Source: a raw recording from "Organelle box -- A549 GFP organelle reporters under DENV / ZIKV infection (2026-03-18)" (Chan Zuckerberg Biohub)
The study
Live human lung adenocarcinoma A549 cells, each well carrying one GFP-tagged organelle marker, were imaged in 3D every 6 h on a spinning-disk confocal under Dengue virus, Zika virus or no infection (two uninfected wells).

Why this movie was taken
It is one field of a systematic collection, not chosen for what it shows. For this marker there are 8 Dengue fields (well C2), 9 Zika fields (D2) and 16 uninfected fields (A2, B2). This field is from Dengue well C2. Left, grey: GFP-tagged TOMM70, a mitochondrial outer membrane marker, as a maximum projection that may not span the cells' whole depth; gamma 0.7, brightest parts can saturate. Right, grey: label-free phase of the same field, one plane. 0.353 µm per pixel. Four frames: 0, 6, 12 and 18 h after the first; filming began a few hours after virus was added, dose not given. No channel reports which cells are infected. Cells can move, divide or detach unseen between frames. Contrast is fixed; bleaching, drift and focus are uncorrected. Fields of one well may overlap and are not independent replicates.

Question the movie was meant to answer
In a well given Dengue virus, do the TOMM70 signal's distribution or brightness, or the cells' number and shape, change over 18 h, and how does this compare with the uninfected and Zika fields?

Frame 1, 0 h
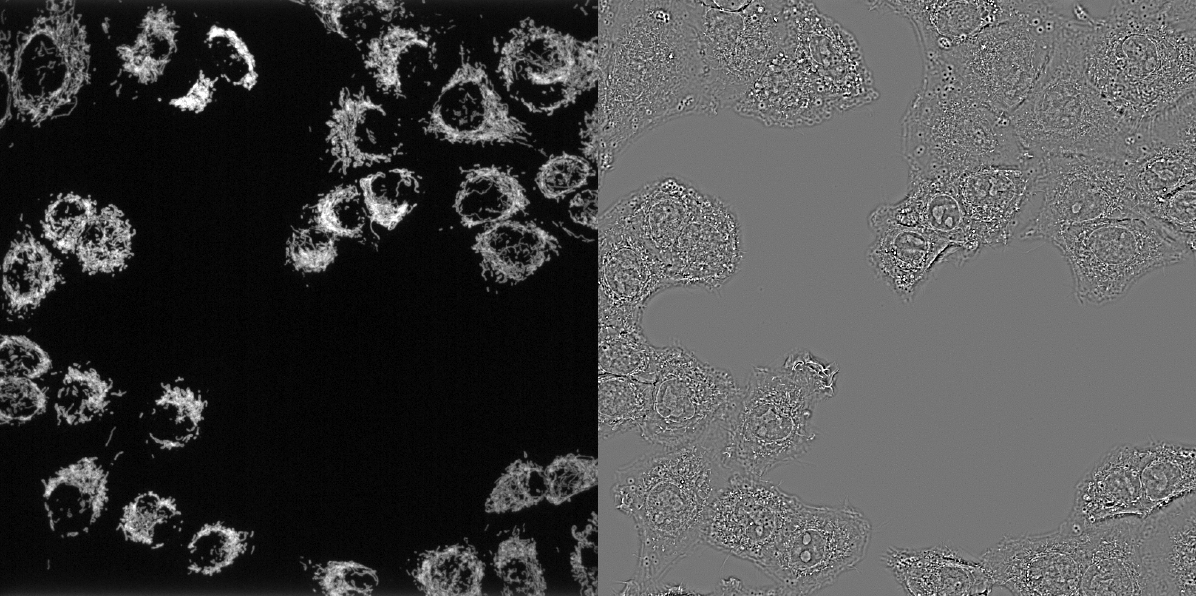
These A549 lung epithelial cells carry GFP on TOMM70, a receptor on the mitochondrial outer membrane that takes precursor proteins from cytosolic Hsp70 and Hsp90 and passes them to the import pore. The marker therefore outlines the mitochondria but does not report their membrane potential or respiration. Fusion, fission and transport along microtubules normally keep the network in balance. Dengue replicates on ER membranes, which touch mitochondria, and in other work its proteins have been reported both to elongate mitochondria and to cleave mitofusins. TOMM70 also helps relay antiviral signalling from MAVS, so both network shape and marker level are worth following.

At this point, a few hours after virus was added, most cells look healthy. They lie spread in islands with cell-free space between them, and phase shows many intact nuclei with nucleoli. Their mitochondria form short tubules and threads around the nucleus, often heaped on one side, while the thin cell margins hold few. Cells already differ: one at the upper left has long filaments, whereas a nearby pair of compact masses, from one or two cells, is much brighter, perhaps through higher expression or denser packing. Since infection is not marked, none of this variation can yet be assigned to Dengue; this frame is the field's own baseline, not an uninfected control.

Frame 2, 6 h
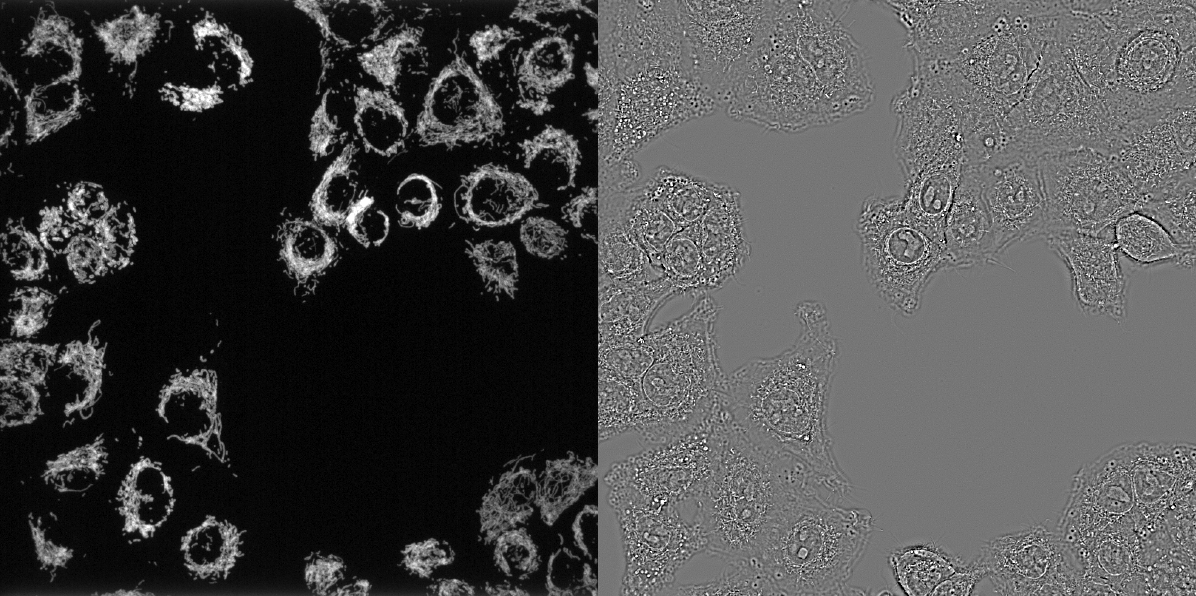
The cells migrate and very probably divide, with no field-wide mitochondrial collapse or fragmentation. In the compact left island four networks stand where two were. At the lower left one cell has become two, with a nucleus and a smaller network each, and the tip of the upper island has gained a fourth network. The lower-right island also holds more nuclei, though cells entering the field could contribute. A cell at the lower left has stretched into the free space, with mitochondria trailing into its extension, as motor transport along microtubules would produce.

Mitochondrial arrangement is diversifying. At the island's tip the tight ring and the dense bundle lie around two neighbouring nuclei where there had been one network, so they are probably in recent daughters that are still small and thick; Dengue-driven ER remodelling is a possible alternative, untested here. To the right, a smooth, refractile cell and its narrow neighbour each hold about half of the mitochondria of the single cell that lay there before. They are probably sisters respreading after division, which fits the refractile cell's filamentous mitochondria better than mitotic entry or detachment. The initially bright masses stay bright, but each lies beside its own nucleus and the two nuclei touch. They therefore belong to two closely apposed cells or to one binucleate cell, and their brightness predates this interval.

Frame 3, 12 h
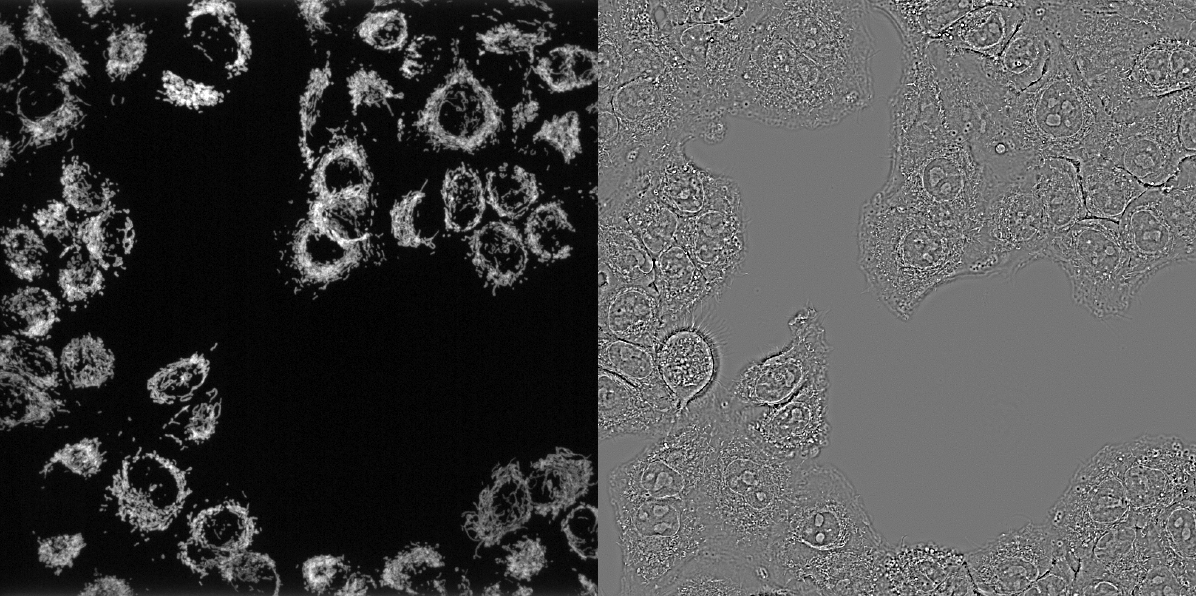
The cells are still dividing and respreading, with no field-wide mitochondrial collapse or obvious cell loss. At the lower left, the stretched cell has probably divided: two nuclei and two mitochondrial networks, with a border between them, now occupy its place. On the right of the upper island, four networks stand where three were. The large upper cell is the likely mother, because two networks each about half its size now lie in its place. The refractile cell there has flattened beside its probable sister. Along the bottom, spreading margins have bridged the gap between the lower-left cells and their neighbours. On the left, another cell has rounded up with retraction fibres and mitochondria throughout its body, which suggests mitotic entry.

The tight, bright mitochondrial bundles at the island's tip have loosened into broader, dimmer rings and a crescent, and the left island's clumps have opened out. Respreading after division or crowding would explain this, and it argues against progressive viral compaction in these cells. Several right-hand cells hold shorter tubules, possibly from division-linked fission, since mitochondria in other cells fragment from G2 into mitosis (PMC3542011); a viral contribution remains untested.

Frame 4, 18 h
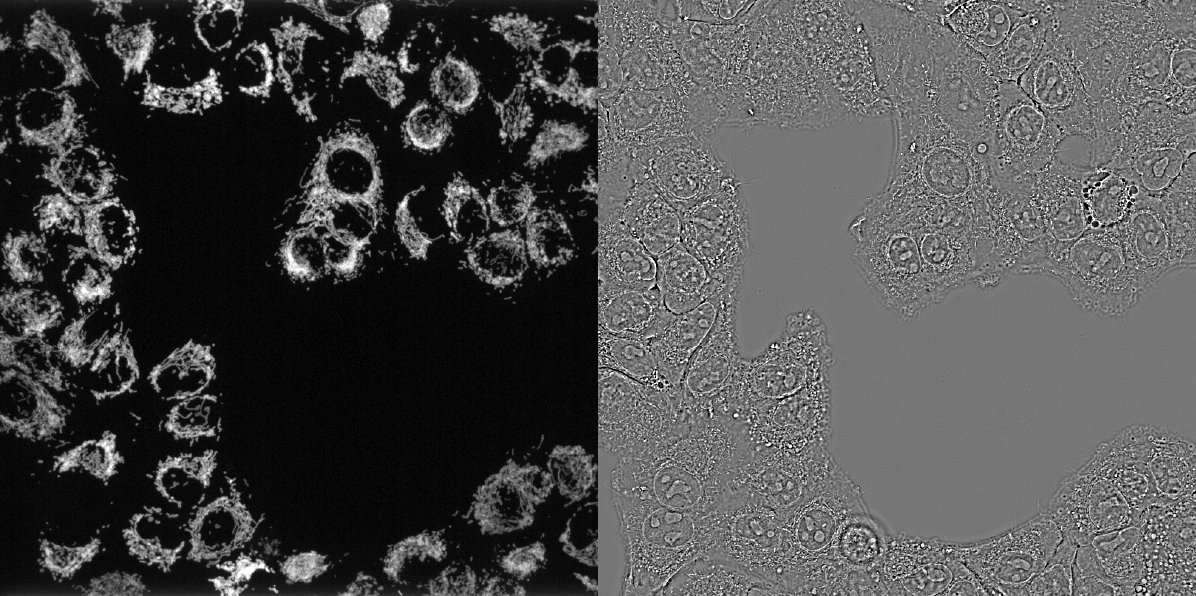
The cells keep dividing and spreading into free space, and their mitochondria still form peripheral tubules and perinuclear networks. The left cell that had rounded up is replaced by flat neighbours with long filaments, supporting mitosis followed by respreading and fusion. At the upper island's tip, one ring has become two small nuclei with bright mitochondrial crescents, very probably daughters. A large upper-right cell has given way to a pair with the same bright crescents, and a lower-left cell to another pair. Spreading margins have closed the cleft between the two upper islands and the notch beside the left island.

A few cells look different. The bright region now surrounds three nuclei, so division has probably added a cell; its mitochondria have spread over a larger area as beaded chains and rods, less bright per area. At the bottom, a very bright, clumped mass lies where a dim network was, either a contracted cell or a bright newcomer. Above it, a small round cell shows only a few dim, blurred TOMM70 spots. The cell that rounded up 6 h earlier was imaged with mitochondria throughout, so a dying or detached cell is likelier than mitosis out of range. One right-hand cell has gained dark vesicles around its nucleus, perhaps lipid droplets or vacuoles, without network collapse.

Over 18 h this field shows growth, without general mitochondrial disruption or lasting brightness change. Infection is unmarked, so this frame alone shows neither resistance nor a subtle Dengue effect.

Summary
TOMM70 marks the outer membrane of mitochondria, whose fusion, fission and microtubule transport shape the network as cells spread, crowd and divide. At 0 h, A549 cells lie in separate islands, with mitochondrial tubules heaped around their nuclei. By 6 h, networks have probably doubled by division in the left island, at the lower left and on the right, and the tip of the upper island holds tight rings and bundles, probably in recent daughters. By 12 h, much of this packing has loosened, further cells have probably divided, the bottom gap is bridged, and a left cell has rounded up with mitochondria throughout its body. By 18 h, flat neighbours occupy its place, probable daughters with bright crescents lie at the island's tip and in the upper right, and the two upper islands have joined. Cell cover rises from about 62 to 75% of the field, and mitochondrial networks, counted by eye, from just over 30 to about 50, including cells cut by the edge. Migration contributes an unknown share. Most networks remain tubular and perinuclear.

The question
Partly answered. TOMM70 shows no lasting field-wide change: median brightness within mitochondria is level, and the total rises with cell cover. Cell number rises, and shape changes mostly fit migration, division and respreading. Five other fields (two uninfected, one Dengue, two Zika) behave alike: cells multiply and spread in all of them, and signal per cell-covered area changes little, except for a rise of about 17% in one uninfected field. Mitochondrial pieces shorter than about 5 µm grow from 11 to 13% of mitochondrial area here and from 9 to 13% in the second Dengue field. The uninfected fields give 10 to 10% and 10 to 12%, the Zika fields 11 to 14% and 8 to 14%. Dengue is therefore not separable from uninfected on these measures. Zika's slightly larger rise is only a hint, because parts of one field differ as much and the measure would miss modest fragmentation. Infection is unmarked, the dose is unknown, and one or two fields per well cannot show a treatment effect. In A549 cells given a high Dengue dose, impaired mitochondrial fusion was shown at 24 h and later (PMC4696832), so an effect may lie beyond this window or in a minority of cells.

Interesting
1. Mitochondria form tight rings, bundles or crescents mainly in small paired cells that have probably just divided: at the tip at 6 h, loosening by 12 h, and again at the tip and upper right at 18 h. Reversible packing probably follows cell height during respreading (moderate confidence). Frequent 3D imaging with a membrane or tubulin marker, through mitosis and on adhesive patterns of different area, would test this.

2. Mitochondria in the lower-right island stay dim, whereas one upper-left region, with two touching nuclei at first and three by 18 h, stays bright while its mitochondria spread into beaded chains. Related cells could inherit tag expression (low confidence); depth and dense packing also contribute, and saturation hides the early texture, so swelling cannot be claimed. Lineage tracking and TOMM70 quantification against a second mitochondrial marker would separate these.

3. At 18 h one right-hand cell has dark perinuclear vesicles with its mitochondria still networked, and a round, TOMM70-poor cell lies above a bright clumped mass. A cell with similar vesicles appears in the other Dengue field at 12 h, but uninfected fields also hold rounded, vesicle-rich cells at 18 h, so none of this is specific to Dengue. Lipid-droplet, lysosome and cell-death dyes, followed by staining for Dengue NS3 or double-stranded RNA, would identify them and test a link with infection.

